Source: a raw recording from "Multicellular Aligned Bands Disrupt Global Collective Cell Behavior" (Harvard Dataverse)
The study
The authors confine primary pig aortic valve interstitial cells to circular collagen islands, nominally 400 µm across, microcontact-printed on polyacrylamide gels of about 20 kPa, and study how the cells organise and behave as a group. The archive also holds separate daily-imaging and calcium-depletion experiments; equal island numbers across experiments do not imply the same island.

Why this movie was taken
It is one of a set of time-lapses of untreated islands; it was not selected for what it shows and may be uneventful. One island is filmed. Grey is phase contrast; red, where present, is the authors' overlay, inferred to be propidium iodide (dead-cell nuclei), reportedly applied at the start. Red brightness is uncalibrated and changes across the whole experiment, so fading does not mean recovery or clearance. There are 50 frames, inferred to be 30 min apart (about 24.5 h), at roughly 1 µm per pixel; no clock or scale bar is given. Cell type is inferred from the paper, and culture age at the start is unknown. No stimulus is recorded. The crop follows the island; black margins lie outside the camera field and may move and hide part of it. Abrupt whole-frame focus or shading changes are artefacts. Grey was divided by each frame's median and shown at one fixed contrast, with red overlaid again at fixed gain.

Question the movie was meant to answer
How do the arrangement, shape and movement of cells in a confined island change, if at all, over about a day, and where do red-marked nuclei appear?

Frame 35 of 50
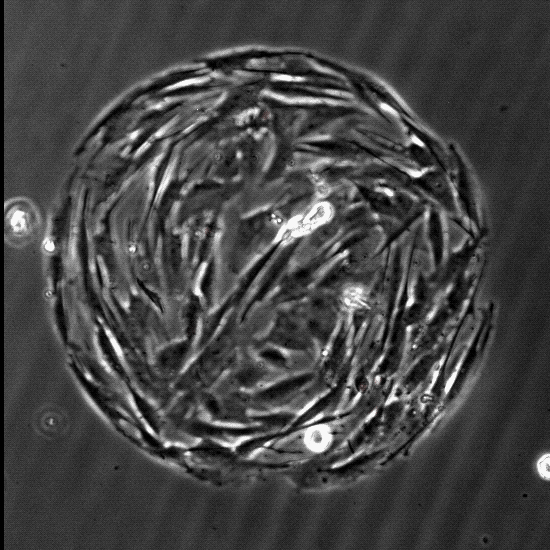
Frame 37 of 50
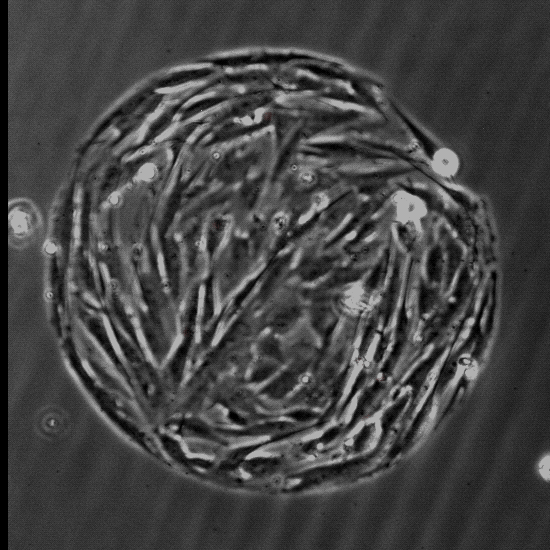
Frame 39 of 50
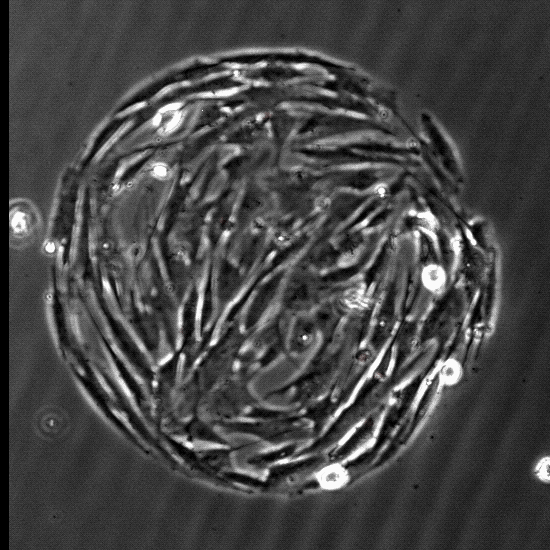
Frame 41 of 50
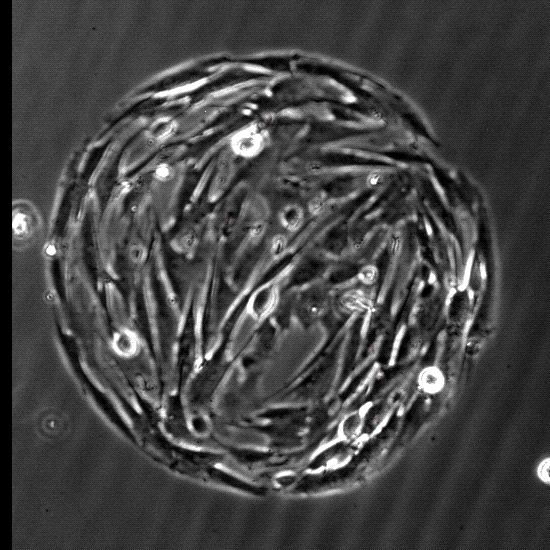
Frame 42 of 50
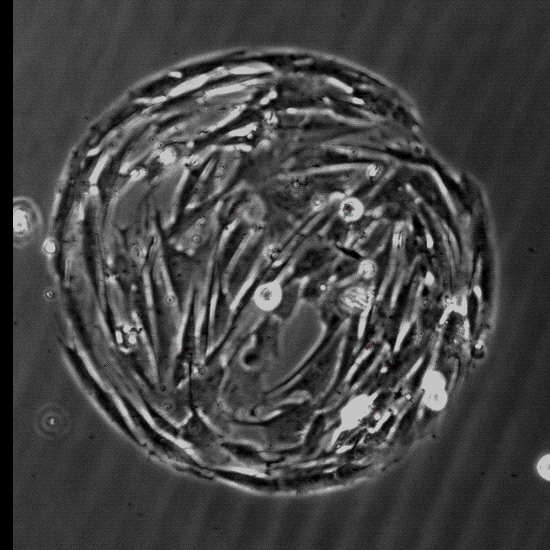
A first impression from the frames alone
The interior gap seems to open behind a flat cell that migrates away, rather than by a tear in the sheet. Seen: a small bright granule in the lower interior moves steadily upward from frame 36 to 42, by very roughly 80-90 µm judged from the contact sheets. In frame 39 it lies within a curved, flat-cell outline, and in frame 40 in a dark rounded cell region at the top of the smooth patch. The patch, as featureless as bare gel, appears along the path just left (frames 39-42). Inference: a broad, flat cell carrying the granule crawled toward the denser bundles and its place was not refilled, so the sheet can lose local confluence by one cell leaving. The notes attribute the shifting borders to tension or a retracting edge and do not link them to this cell. Whether the granule is inside that cell is unproven.

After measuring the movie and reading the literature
Small gap trails a crawling cell, then refills
In one crowded disc of heart-valve cells, we saw one small smooth, bare-looking patch open where a flat cell had just been, lengthen as that cell moved on, and largely disappear again within about three and a half hours.

This is one event in one of four islands. Without membrane, collagen or force labels, and with 30 min between frames, neither the force behind it nor bare substrate can be tested; what follows concerns geometry.

A bright granule in the lower interior moves 100 px (about 100 um) up-right over frames 36-42, found in all seven frames, while the island drifts at most 3.5 px per frame. A smooth patch is essentially absent in frame 38, present in 39, largest in 41-42 (568 and 536 px2) and down to 57 px2 by 45.

The sequence looks like a cell leaving. In frame 38 a dark cell body with a narrow tail covers the site, the granule at its edge. In 39 an outline containing the granule sits further up, with the patch below; in 40 the granule is central in a rounded cell capping a longer patch. The same pixels go from cell-dark (41) to patch-grey (65). Over frames 39-42 the front advances 72 px and the rear 12 px on the central line, and the right-hand edge, already in place in 38, stays within about 5 px. Recoil on all sides does not predict this. I put opening in one cell's wake at 75%.

Several measurements limit that. The left edge also moved outward, roughly 5-15 px. The front gained 20 px on the granule, which rear retraction could explain but does not prove. A smaller patch was already open ahead of the granule in frame 36, so the zone was loose beforehand; whether this same cell then filled it is not shown. The granule may be debris and may have descended before frame 36. The smoothness test also fires 11 times elsewhere in this island, and those patches were not traced.

The patch does not last: a thin sheet appears to cover it from the left over frames 43-46, although the test fires again at 46. So any loss of cover was brief.

Cell-free gaps in sparse island 3-2 pass the same texture test and are likewise brighter than outside gel, which favours bare substrate. That island's gaps merge and split as cells cross and withdraw. Dense islands 9-1 and 11-2 show smooth patches in 0 and 1 of 25 frames. No other movie shows a tagged cell leaving a gap.

Single-frame phase contrast, without averaging or projection, is unlikely to create this; contrast scaling and halos could make a thin lamella look empty.

The record does not mention it; the paper's text was unavailable. The nearest paper opened models epithelial rupture at defects, a different mechanism. A crawling cell uncovering ground is ordinary; the value is a caution against reading every such gap as a tear.

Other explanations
1. Tear or recoil under tension (about 12%). Against: right ridge fixed, rear moves the same way as the front. For: the left side moved outward, and opening itself falls unsampled between 38 and 39.
2. Free space wandering in a loose zone, granule incidental (about 8%). For: the frame-36 patch and the 11 smooth detections elsewhere. Against: site covered by the cell in 38, uncovered as it moves, and the front follows the granule's direction in 4 of 4 frames. Looseness is probably the permissive background.
3. Patch is a very thin lamella rather than a gap (about 5-10%, overlaps the others). Against: bright halos and gel-like texture; not excluded without a label.
4. Granule is debris, outside the cell or passed between cells (about 40% not inside it). Changes the tag, not the geometry; the possible descent before frame 36 favours debris.
5. Focus, crop or splice artefact (<3%): drift at most 3.5 px per frame, neighbours sharp.

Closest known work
Nearest opened: PMC13469578 (passages read), model of spontaneous holes in monolayers, motivated by MDCK on soft substrates. Same: holes in a cell layer that can have a finite life. Different: epithelial model, rupture from stretch near paired +1/2 defects, radial expansion; here one-ended growth behind one mesenchymal-type cell. Left as new: only this one example in a confined valve-cell island.
PMC10372565 (passages read): fibroblast density near imposed defects; same cell class; the passages read mention no single-cell vacancy.
PMC8478414 (passages read): rat fibroblasts on circular patterns; same geometry; no such gaps in matched passages.
PMC11459176 (opened, searched for gap/hole/vacan, no match): near-confluent motile model.
PMC11525174 (abstract only): epithelial monolayer rupture under stretch, the rival mechanism.
PMC4761371 (abstract only): contact inhibition of locomotion, background.
Established knowledge: a crawling fibroblast retracts its rear and uncovers substrate.

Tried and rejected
Debris template matching for drift hit its search limits; replaced by whole-island phase correlation. Percentile texture threshold inflated frame 46; replaced by fixed SD<3. Axial separations in a check suffer mask erosion; replaced by edge profiles. Intensity flood-fill leaked in 41 and 43, not used. Threshold transverse edges were noisy; replaced by ridge positions, clear on the right, ambiguous on the left. A constant granule-to-edge distance was rejected: it shrinks. Smoothness as a unique signature was rejected (11 detections elsewhere). Frames 1-25 are out of focus and were not scored.

